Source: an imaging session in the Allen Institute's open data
# Nine somatostatin cells that follow the picture, and one fibre that fills the gaps

Somatostatin neurons in visual cortex are expected to respond when there is something to see. In this small field of a mouse's primary visual cortex, nine of them did just that. They answered flashed photographs within about a tenth of a second, responded twice as strongly when the mouse walked, and fell quiet on a blank screen.

The tenth signal ran the other way. It came from a small knot of labelled nerve fibre, which faded after each picture and brightened through each gap. When a picture failed to appear, its signal more than doubled. That pattern is the known signature of VIP cells, the somatostatin cells' chief antagonists, yet here it came from tissue carrying the somatostatin label.

The fibre looks at first like a detector of broken expectations. Something simpler may do: arousal lifts it, pictures hold it down, and it rebounds when they stop.

## The circuit and the experiment

Somatostatin (Sst) cells are inhibitory neurons that pool excitation from nearby pyramidal cells and return inhibition, largely to those cells' dendrites. They and the VIP interneurons inhibit one another. Earlier work shows that Sst cells prefer high contrast, whereas VIP cells prefer low contrast and are often suppressed by strong patterns (Millman and colleagues, eLife, 2020). In the task used here, VIP cells ramp up between familiar pictures and ramp further when one is omitted (Garrett and colleagues, eLife, 2020).

The mouse was a four-month-old male whose Sst cells made the calcium indicator GCaMP6f. One plane, about 350 by 400 µm, was imaged 31 times a second at a depth of 275 µm, probably in lower layer 2/3. Signals are given as percent above baseline fluorescence. They follow firing but do not count spikes. The plane drifted, fastest early on, so comparisons between distant times are rough.

For an hour, one of eight familiar photographs flashed for 250 ms every 750 ms, and the mouse earned water by licking when the picture changed. On 180 occasions the picture was left out. The animal had met these pictures in ten earlier sessions but had never met an omission. Five minutes of grey screen came before and after the task, and ten showings of a 30-second film closed the session.

The mouse caught 53 of 102 changes in the first 27 minutes, and licked on 4 of 15 sham changes. It then caught none of the remaining 190, although it kept walking in short bouts. All measurements below come from this one animal on this one day.

## 1. One patch of tissue responds when the picture is missing

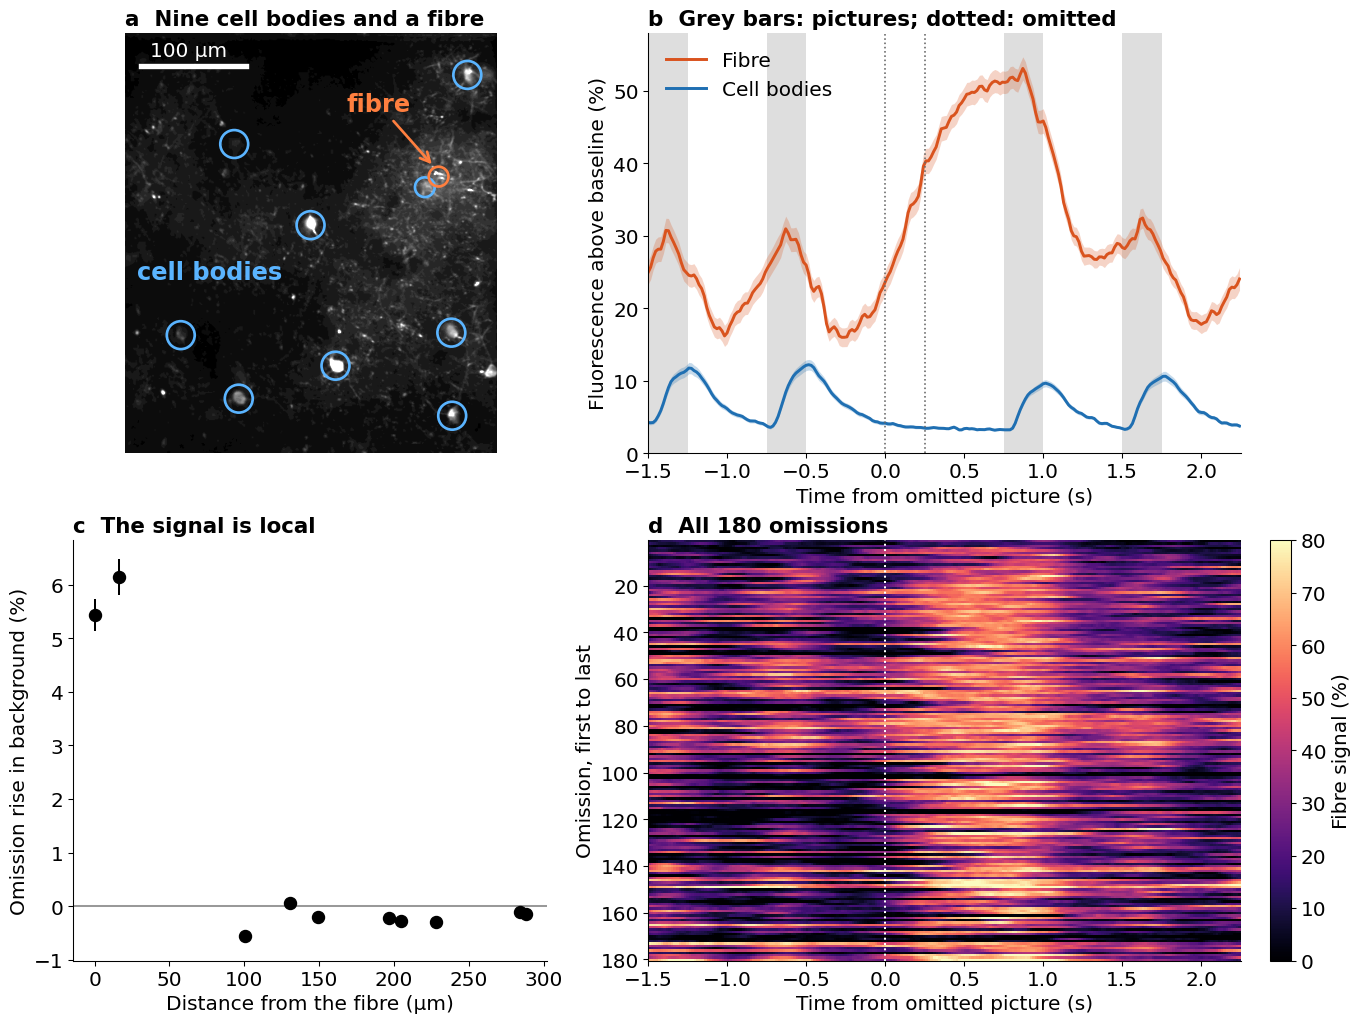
The fibre and the cell bodies ran out of step (panel b). The cell bodies peaked about 270 ms after picture onset and decayed through the gap. The fibre reached its low point about 220 ms after each picture ended, then climbed until about 130 ms into the next.

With no picture to interrupt it, the fibre kept climbing, from 19% before an omission to 50% late in the omitted cycle. It rose on 164 of the 180 omissions (panel d). The average rise was 31 percentage points, while the same measure at shifted times never exceeded 4. The rise was present early, averaging 18 points over the first 15 omissions the mouse ever saw, and doubled over the next 15. It averaged 29 in the first half-hour and 33 in the second, when the mouse had stopped working.

So small a structure could brighten simply by moving into focus, but movement does not explain this signal. The fibre rose by 26 points on the 38 omissions when the mouse neither walked nor licked, and sideways tissue motion accounted for under 2% of its variance. The surrounding mesh of fine labelled branches brightened too, by 5 to 6 points. At eight sites 100 to 290 µm away, the background did not rise (panel c).

No cell body had a convincing omission response. One, lying 17 µm from the fibre, seemed to rise by 6 points, but less than 1 point remained once the glow of the surrounding mesh was fully discounted.

The fibre may be axon or dendrite, and probably belongs to one or a few neurons with cell bodies outside the imaged plane. Its parent could be an unusual Sst cell, since the class contains many subtypes. It could also be mislabelled: fast-spiking cells make up at least 2 to 3% of those this mouse line marks in upper visual cortex, and more in deeper layers (Hu and colleagues, Frontiers in Neural Circuits, 2013).

## 2. The omission response looks like a rebound from suppression

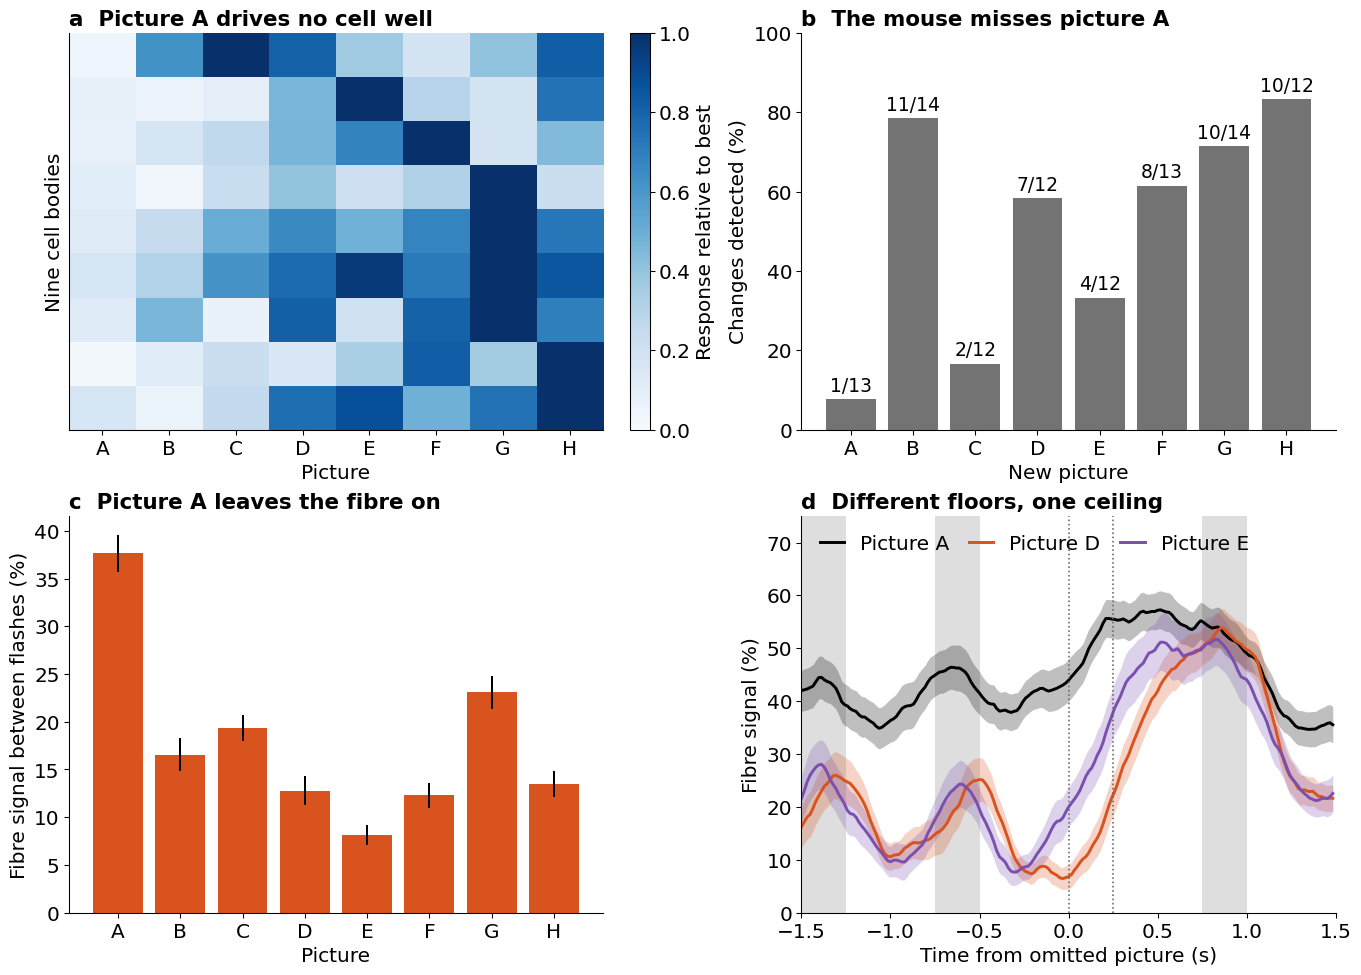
The pictures are lettered here from A to H, from weakest to strongest drive to the cell bodies. Each held the fibre at a different level between flashes, from 8% for picture E to 38% for picture A (panel c). During an omission these differences largely vanished, and the fibre reached 44 to 57% whichever picture had come before (panel d), although a saturating indicator could narrow that range. The size of the apparent surprise therefore depended mostly on how far down the fibre had been pushed. It was 13 points after picture A and up to 39 after the others.

The timing also depended on the preceding picture. Across the seven pictures that clearly suppressed it, the fibre reached half its rise anywhere from 100 to 300 ms after the missing picture was due (p = 0.013 against shuffled pictures). All pictures shared one rhythm, so a pure timing signal should not vary in this way.

The fibre also outlasted the rhythm. When the flashes stopped for good, it averaged 59% over the next 30 seconds, at least as high as during omissions.

Yet removing the pictures was not enough to keep it high. It averaged only 15% on the grey screen before the task. Late in the closing grey period it sank to 17%, no higher than between flashes, although the pupil stayed wide, the mouse kept walking and steady cell-body brightness suggested stable focus. Its high activity thus seems to need recent stimulation, like a rebound that wears off over a few minutes. A contribution from expectation cannot be excluded without varying the rhythm.

The neighbouring Sst cells are an obvious candidate for the brake, but their fluctuations gave no sign of it. For a given picture, a stronger cell-body response went with slightly more fibre activity afterwards (r = 0.20), and the link fell to zero once walking and pupil size were allowed for. Shared input could hide inhibition in such a test, but Sst cells are known to inhibit one another only rarely. My guess is that unrecorded interneurons suppress the fibre's parent cell, or that pictures withdraw an excitatory input from it.

## 3. One picture barely drove the cells, and the mouse usually missed it

Picture A was the weakest or second weakest stimulus for all nine cell bodies, drawing only 2 to 16% of each cell's best response (panel a). It also left the fibre most active. The mouse detected just 1 of 13 changes to it while still working, against 52 of 89 changes to the other pictures (panel b). A picture with little effective contrast could produce all three effects. That is a guess, since the photographs themselves were not available.

The agreement does not amount to a general rule. Picture B was the second weakest for the cells, yet the mouse caught it 11 times in 14, while it caught the stronger picture C only twice in 12. Detection tended to follow Sst drive, but eight pictures are too few to establish a link (r = 0.56, p = 0.15). For a given picture, cell-body responses did not differ reliably between hits and misses.

The fibre seemed to foretell success. The mouse caught 26 of 34 changes when the fibre was most active beforehand, and 11 of 34 when it was least active. But the link weakened to r = 0.15 (p = 0.18) once the pictures, walking and pupil size were taken into account.

Gaps did matter to the mouse. While working, it licked at 37% of unchanged pictures that followed an omission, against 11% of ordinary repeats. The cell bodies gave no extra response to such pictures, and in fact responded about a fifth less.

## 4. Arousal amplifies both signals, in different ways

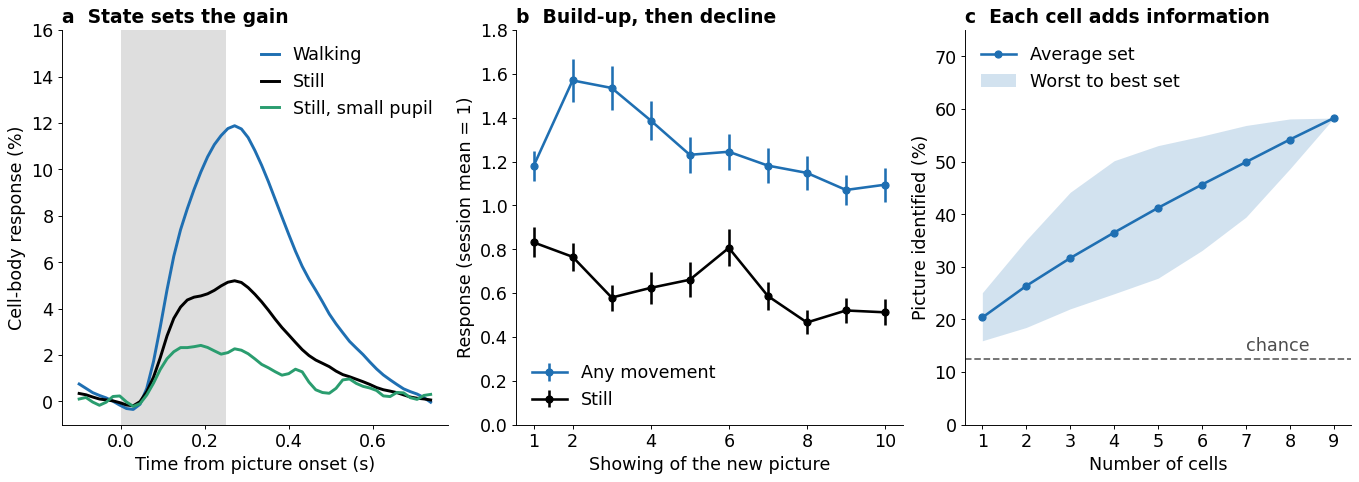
Even a slow walk, averaging about 4 cm/s, multiplied the picture response of every cell body, by 1.9 to 2.7 times (panel a). The effect held in both halves of the hour and was not borrowed from background fluorescence. In the other direction, when the mouse sat still with its pupil below 82% of the usual diameter, responses fell to under half their ordinary still value. These spells, probably drowsiness, were rare, and one of them supplied about half the data. From the smallest pupil to walking, the cells' response spanned more than fourfold.

Whether the mouse was working seemed to matter much less. During walking, the population response was 1.36 times its session average in the first half-hour and 1.35 in the second. Responses during stillness did decline, from 0.76 to 0.57.

The fibre followed the same states. Between flashes it stood at 25% during walking, 10% during stillness and 1% when the pupil was small. Its fluctuations ran 0.2 to 0.4 seconds ahead of the pupil's (r = 0.3 to 0.4).

The closing grey screen separated the two kinds of signal. There, walking still raised the fibre by 15 points, but raised none of the eight cell bodies outside its patch by as much as one point. Movement thus activated the fibre without any picture, while it chiefly amplified visual input to the cell bodies.

Other studies also find that locomotion boosts Sst responses to visual stimuli (Pakan and colleagues, eLife, 2016; Dipoppa and colleagues, Neuron, 2018). The second found an increase on a grey screen as well, which these slow walks barely produced. The cell bodies probably inherit much of their gain from more active pyramidal cells. The fibre's parent might respond directly to an arousal transmitter such as acetylcholine.

## 5. The second showing of a new picture beats the first

A change detector should respond most to the first showing of a new picture. These cells responded 25% more to the second, across 281 changes (p < 0.0001). Seven of the nine showed a significant increase, of 18 to 66%. All nine then adapted, and by the eighth to tenth showing the population response was a third below its peak.

The build-up did not depend on licking or reward, since it was still 20% on changes with no lick. It did go with movement (panel b). The second response was 35% larger than the first when the mouse moved at some point around the two flashes, and 6% smaller, an insignificant difference, when it stayed still throughout. Stillness before the change alone left a build-up of 22%, so the change itself may rouse the mouse and raise the cells' gain.

The mouse's correct licks came about 430 ms after a change, well before the second showing. The strongest Sst activity therefore arrived after the decision, and seems better placed to damp a continuing stimulus than to announce a new one.

Two other causes of the build-up are possible. Excitatory synapses onto Sst cells are known to strengthen with repeated use, and calcium left from the first flash may make the indicator more responsive to the second. Either would also explain the weaker response after an omission.

## 6. A handful of inhibitory cells can identify the picture

Pooling local excitation did not erase these cells' selectivity. Every one distinguished among the pictures, and five different pictures served as favourites. A typical cell gave more than half its best response to four of the eight, with a range from one to six.

From a single flash, one cell identified the picture 20% of the time on average, judged on held-out stretches of the session, where chance was 12.5%. Five cells reached 41% and all nine reached 58%, with no sign of levelling off (panel c). Five flashes together raised the nine cells to 82%.

The information lay mostly in which cells responded, because their summed activity managed only 24%. It also depended on state, reaching 66% during walking and 49% during stillness. The same cells said little about whether the picture had just changed: they scored 0.60 on a scale where 0.5 is chance and 1 is perfect. On that scale they told walking from stillness at 0.77, and the fibre alone did so at 0.81.

Timing varied with both the cell and the picture. Among 40 clear pairings of the two, responses reached a fifth of their peak at a median of 84 ms and half at 120 ms, with half-times ranging from 80 to 208 ms. All five cells that answered both pictures H and D responded sooner to H, by 20 to 52 ms. The slowest response belonged to a narrowly tuned cell whose signal for picture E peaked about 90 ms after the picture had gone.

Each Sst cell probably samples a different set of pyramidal cells. If so, the inhibition returned to the circuit has a pattern and a timing particular to each scene.

## 7. A film drove the cells harder than the flashes did

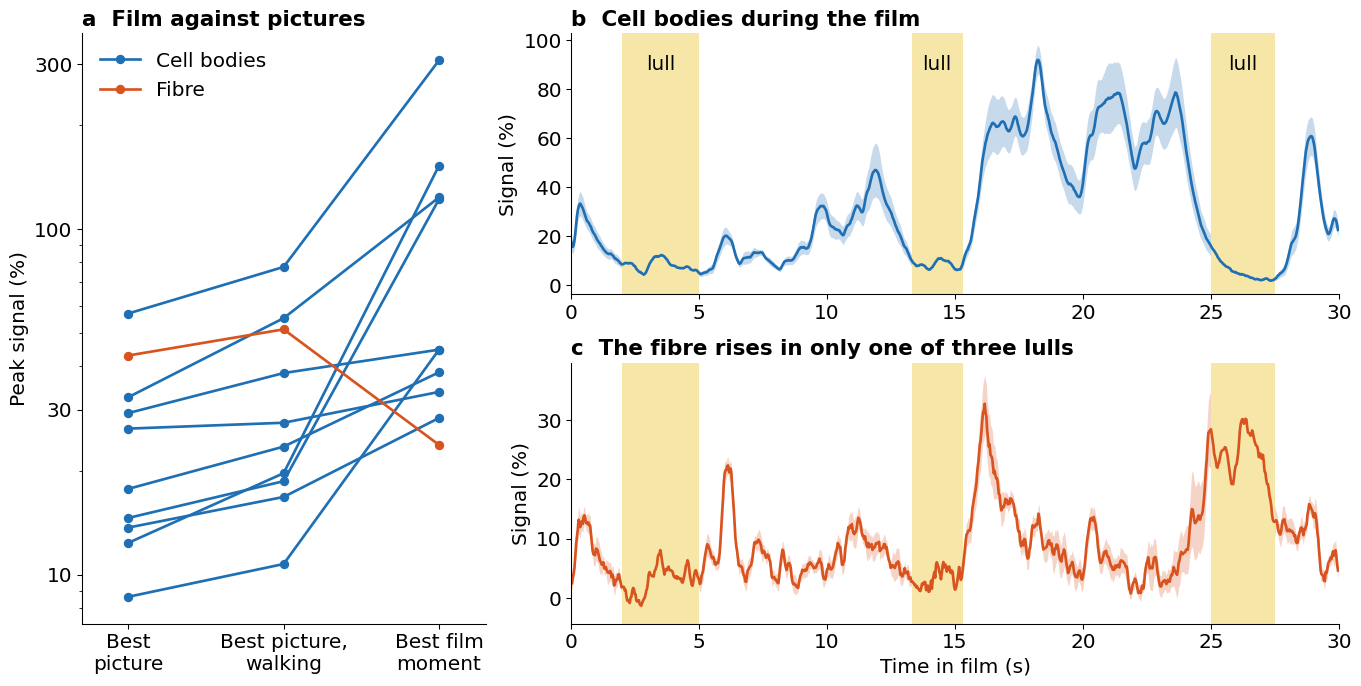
The film drove all nine cell bodies harder than their favourite photograph did. A cell's best film moment, measured on separate showings from those that identified it, was 1.3 to 12 times its average response to that picture, with a median of four (panel a). The film took up 8% of the viewing time, yet for eight cells it held more than half of their strongest 1% of moments.

Two of the quietest cells in the task changed most. They peaked at only 12 and 14% for their best pictures, but at 147 and 123% in the film. One was the slow, narrowly tuned cell described above.

Arousal probably explains part of the difference. The pupil was wider in the film, and against pictures seen while walking, the median advantage shrank to just over twofold. It persisted, though, for eight cells in the last six showings, when the mouse hardly moved. Continuous, moving input probably recruits strengthening synapses and accumulates calcium in a way that a quarter-second flash cannot. The photographs' familiarity may also play a part.

The fibre again went its own way. Its longest burst came in the film's deepest lull for the cell bodies, about 25 to 27.5 seconds in (panels b and c). There the cell bodies averaged 7%, against 33% in the rest of the film, while the fibre averaged 25%, against 8%. It rose there in all ten showings, although nothing had been omitted. The surrounding mesh did not, so the two may have partly different sources.

Quiet cell bodies were not enough, however. In two earlier lulls they averaged 8%, and the fibre stayed at just 3%. Only the last lull followed eight seconds of intense drive, which would suit a rebound. The fibre also had brief peaks near 6 and 16 seconds, so some visual features evidently excite it. Over the whole film it was uncorrelated with the cell bodies (r = 0.03).

## What this field suggests

The nine cell bodies behave like feedback inhibition that is specific to the scene, scaled by arousal and strongest under sustained input. Among them runs at least one labelled neuron that is most active in an alert animal just after pictures stop. If the brightening branches are inhibitory axons, a gap in the visual stream does not lift inhibition evenly. Most Sst output falls away while one small territory receives more.

One fibre in one mouse cannot show how common such cells are. It does show that a large, reliable omission response can appear in Sst-labelled tissue on the first day of omissions, and it suggests that such a response need not be a prediction.

